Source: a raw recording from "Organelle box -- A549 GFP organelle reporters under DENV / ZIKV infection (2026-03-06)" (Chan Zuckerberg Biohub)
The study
Live human A549 lung adenocarcinoma cells, each well carrying one GFP-tagged organelle marker (MAP4, TOMM70, VPS35, ATG101, ATP1B3 or PEX3), are imaged in 3D every 6 h on a spinning-disk confocal, in two uninfected wells, one dengue-infected and one Zika-infected well.

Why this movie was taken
It is one field of a systematic collection made to compare organelles across these conditions, and was not chosen for what it shows. It comes from Zika well D2 (9 fields with this marker; fields may overlap and are not independent replicates). Left: GFP-tagged TOMM70, a mitochondrial outer membrane marker, as a maximum projection that may not span the whole cell depth (gamma 0.7; brightest parts can saturate). Right: label-free phase reconstructed from brightfield, one plane. Scale 0.353 µm per pixel. There are only 4 frames, at 0, 6, 12 and 18 h after the first; filming began a few hours after virus was added, dose not given. No channel reports which cells are infected. Cells can move, divide or detach unseen between frames. Bleaching, drift and focus are not corrected.

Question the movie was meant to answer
Do the mitochondrial signal and the cells' appearance, number or position change over 18 h in the Zika-infected well, and if so, how and when?

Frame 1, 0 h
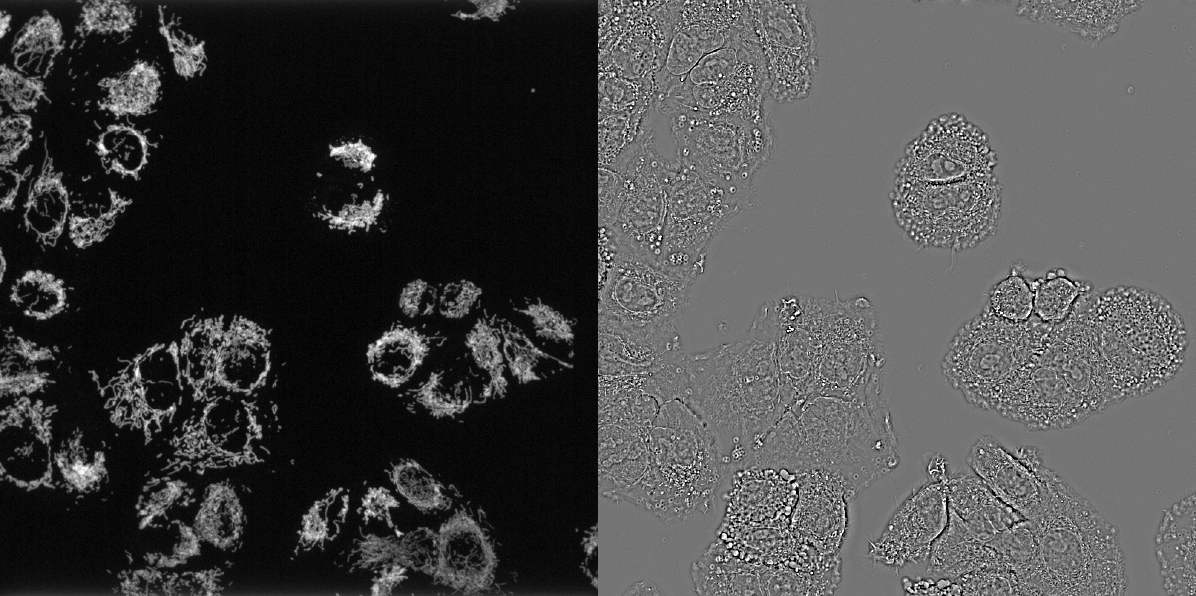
These are A549 lung epithelial cells growing as islands with open substrate between them, each carrying a mitochondrial network that continually fuses, divides and travels along microtubules. TOMM70 sits in the outer membrane as a receptor that helps bring cytosol-made proteins into the organelle, so its GFP signal reports where mitochondria lie and how they are shaped, not their membrane potential or respiration. In other work, Zika virus replicates on remodelled ER, which contacts mitochondria, and TOMM70 also takes part in antiviral signalling through MAVS. Infection has been reported to alter mitochondrial fission and fusion, with effects that vary by cell type. The movie asks whether such changes, or cell loss, appear here.

At this point most cells look attached and intact. In the spread central group, mitochondria form separate threads and branched tubules around dark nuclei, thinning toward the edge; elsewhere they crowd into perinuclear rings or dense caps. The isolated pair keeps its mitochondria away from their shared border, and two small, rounded neighbours on the island below it are probably recent daughters. Several cells are packed with granules or vesicles of unknown identity. This variety already exists hours after virus addition, so without an infection marker or earlier frame it cannot be assigned to Zika.

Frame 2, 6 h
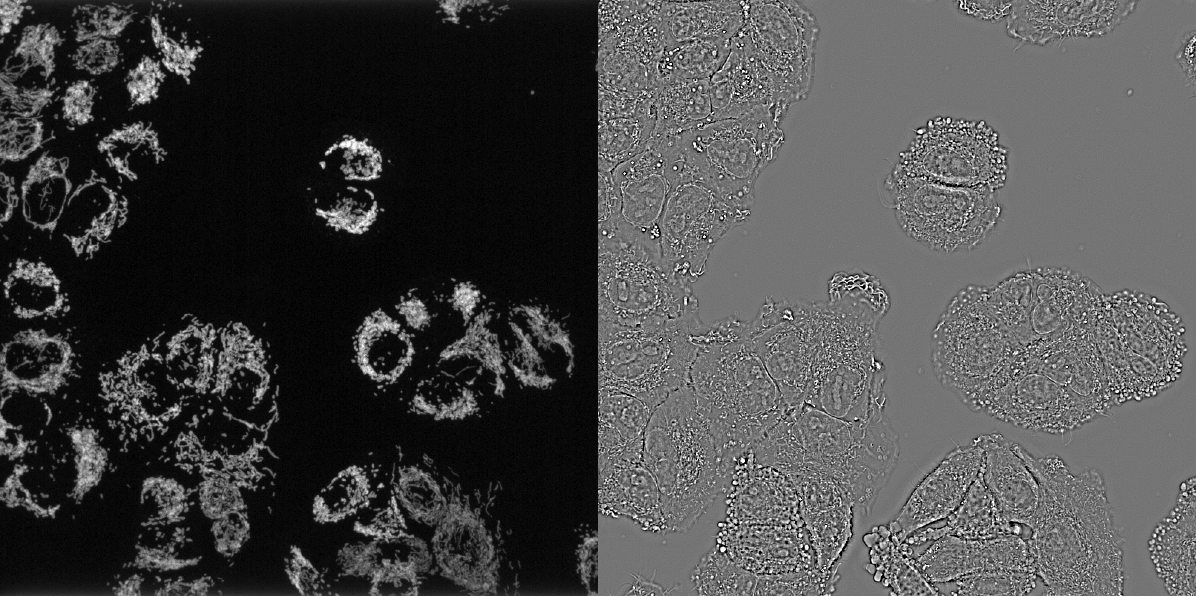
The mitochondrial balance in the central group has probably shifted toward fission. Long branched tubules have largely given way to short rods and small curls around the same nuclei, with a few long threads left at the edge, and the ring-shaped network nearby is also more granular. The spread cell at the bottom island still holds fine filaments, so the change varies by cell and is not simply lost focus. Zika could drive this, but so could metabolic or light stress, or the cell cycle; TOMM70 shape alone cannot decide.

The islands remain attached and continue to rearrange. The two rounded neighbours have flattened into their island with compact mitochondria, which fits recent daughters respreading. Below the central group, two small networks lie where one oval network was, possibly another division. A crumpled body at that group's upper edge and a bleb cluster beside the bottom island show little TOMM70; they may be ruffles, blebs or dying-cell remnants. Widespread cell loss is not evident.

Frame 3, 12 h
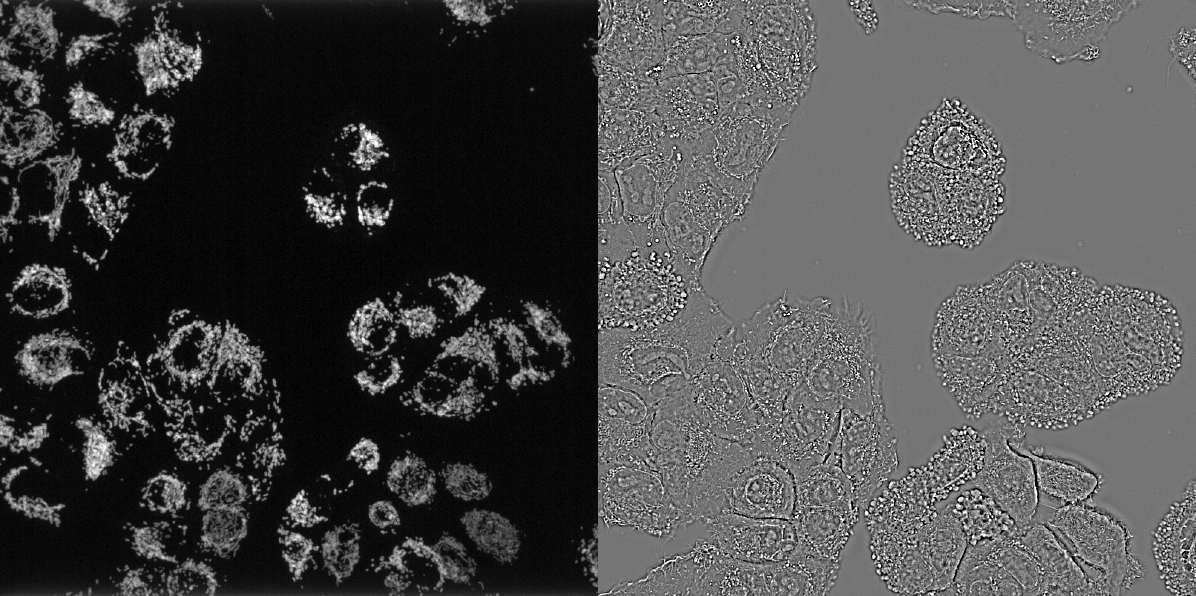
The shift toward short mitochondria has gone further and wider. In the central group, curls and rods have become mostly separate stubs and dots, with a few threads left on its left side, and many cells of the right island, the bottom island and the left island's free edge now hold short pieces too. Two intervals in one direction favour sustained fission, reduced fusion, or both. The compact pair just below the central group keeps a fine, meshed network, so the response still differs between cells and poor focus does not explain it. Zika-induced stress is possible, but so are culture or light stress.

Proliferation has probably continued. The central group shows about six nuclei where it had four, the isolated pair holds three mitochondrial masses, and the right island has two where one ring was; all fit divisions missed between frames, although cells may also have moved in. Mitosis itself fragments mitochondria [PMC8595210], so recent division may explain part of the shortening.

In the bottom island a triangular cell has probably contracted into a body covered in large vesicles or blebs: where its TOMM70 network covered about 230 µm² at 6 h, a tight ring of about 80 µm² remains. That fits a dying cell, though fate is unproven. Compact ovals replace the filamentous spread cell nearby, suggesting division or retraction. A left-edge cell gains a belt of granules while cells below the central group lose theirs. The islands persist without widespread loss.

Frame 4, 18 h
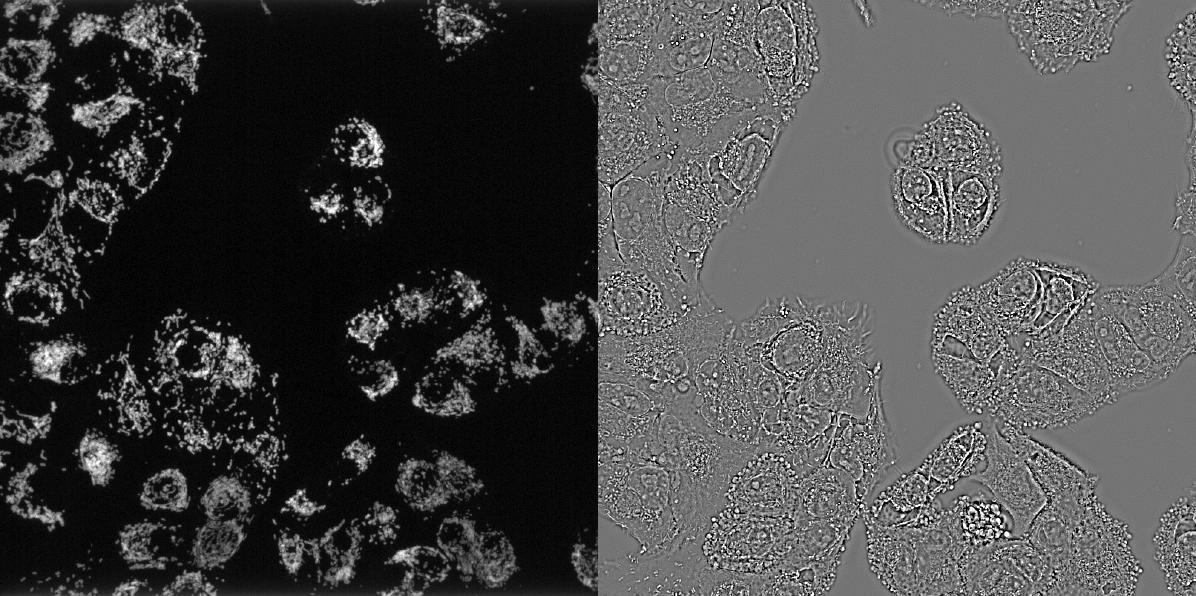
Mitochondria keep fragmenting rather than levelling off. The central group now holds mostly isolated rods and dots, and the network there shows about 0.58 free ends per µm, against 0.49 at 12 h and 0.39 at 0 h. The left, right and bottom islands and the isolated trio change the same way; in the left island, where a cell held long, bundled threads at 12 h, mostly short rods lie. The compact pair below the central group and some cells farther into the left island keep meshes, so cells still differ. The cell below the granule-belted one has drawn its arcs into a dense mass beside its nucleus, perhaps through altered microtubule transport.

The isolated trio shows two lower cells, each with a nucleus, separated by a sharp border, which strengthens the division reading. In the trio, and in some cells of the right and left islands, nuclei now stand out sharply, some indented by a granular mass, with slit-like gaps along cell borders. This could be early retraction or a flavivirus replication zone pressing on the nucleus, but a shifted focal plane could add to it.

In the bottom island, cells that looked retracted have respread, although their mitochondria are now granular. The vesicle-covered body stays small, and its TOMM70 ring has broken into clumps. Granules have thinned in the trio and returned below the central group, where they were already present at 0 and 6 h, so they show no steady progression. The islands persist without widespread loss; attributing the mitochondrial shift to Zika still needs an infection marker.

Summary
A549 cells maintain their mitochondrial network by balancing fusion with fission and by moving mitochondria along microtubules. TOMM70-GFP shows the network's shape and position, not its function. At 0 h the central group held threads and branched tubules, while other cells had perinuclear rings, caps or fine filaments. By 6 h short rods and curls had largely replaced the central group's tubules, by 12 h stubs and dots predominated there and short pieces had appeared in every island, and by 18 h the network was more broken still, probably through more fission, less fusion, or both. A compact pair below the central group kept a finer mesh at 12 and 18 h, so the response was uneven.

The epithelial islands stayed attached and rearranged. The isolated pair had become three cells by 12 h, with a clear border between the lower two at 18 h, which fits a division between 6 and 12 h; the central group went from four to about six nuclei in the same interval. Bottom-island cells retracted or divided by 12 h, and some had respread by 18 h, while one probably contracted into a small, vesicle-covered body. Granules came and went locally.

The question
The movie answers partly. Mitochondria shorten progressively in most of the field. Free ends per µm of network rise from 0.38 to 0.41, 0.43 and 0.51 at 0, 6, 12 and 18 h, with the largest step last, and in the central group from 0.39 to 0.58. Two other fields of this Zika well change alike (0.33 to 0.45 and 0.39 to 0.47), whereas three fields from two uninfected wells change little (0.33 to 0.37, 0.35 to 0.35 and 0.34 to 0.39), and the images do not become less sharp. Ordinary culture, imaging or loss of focus therefore does not readily explain the shift. It fits infection, and Zika is reported to fragment mitochondria in retinal epithelial cells [PMC7381349] and neural stem cells [PMC7785723]. With one Zika well and no infection marker, however, this remains an association. Perinuclear crowding shows no common direction, and TOMM70 brightness cannot be read as protein amount. Cell number probably rises locally, most convincingly in the isolated pair. Widespread rounding or loss is absent, which fits A549 cultures in which Zika-driven rounding began around 24 h after infection [PMC9431523]. Sharply outlined, indented nuclei with slits between cells appear at 18 h and may be an early change. Granule belts and a vesicle-packed body also occur in uninfected wells, so they do not mark infection.

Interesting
1. The compact pair below the central group keeps meshed mitochondria while neighbours fragment. One oval network lay there at 0 h and two at 6 h, so they are probably sisters sharing a metabolic or cell-cycle state, or may be uninfected. The contrast is fairly clear, its cause unknown. Frequent imaging with lineage tracking, then viral-antigen and cell-cycle staining, would test this.

2. In the isolated pair, mitochondria lie on the sides away from the shared border at 0 h, and the lower cell keeps this arrangement at 6 h. Cell contact or a recent division may orient microtubule transport. The asymmetry is clear, the mechanism speculative. Centrosome and microtubule imaging, with E-cadherin blocked, could test it.

3. In the bottom island, a triangular cell at 6 h is probably the vesicle-covered body seen at 12 and 18 h: the TOMM70 area falls from about 230 to 80 µm², and the ring left at 12 h is in clumps at 18 h. It could be a dying cell awaiting extrusion or engulfment, or a vacuolated living one. The contraction is fairly clear, its fate and link to Zika unknown. Caspase, membrane-integrity and lysosome dyes with viral staining, imaged every few minutes, would distinguish these.

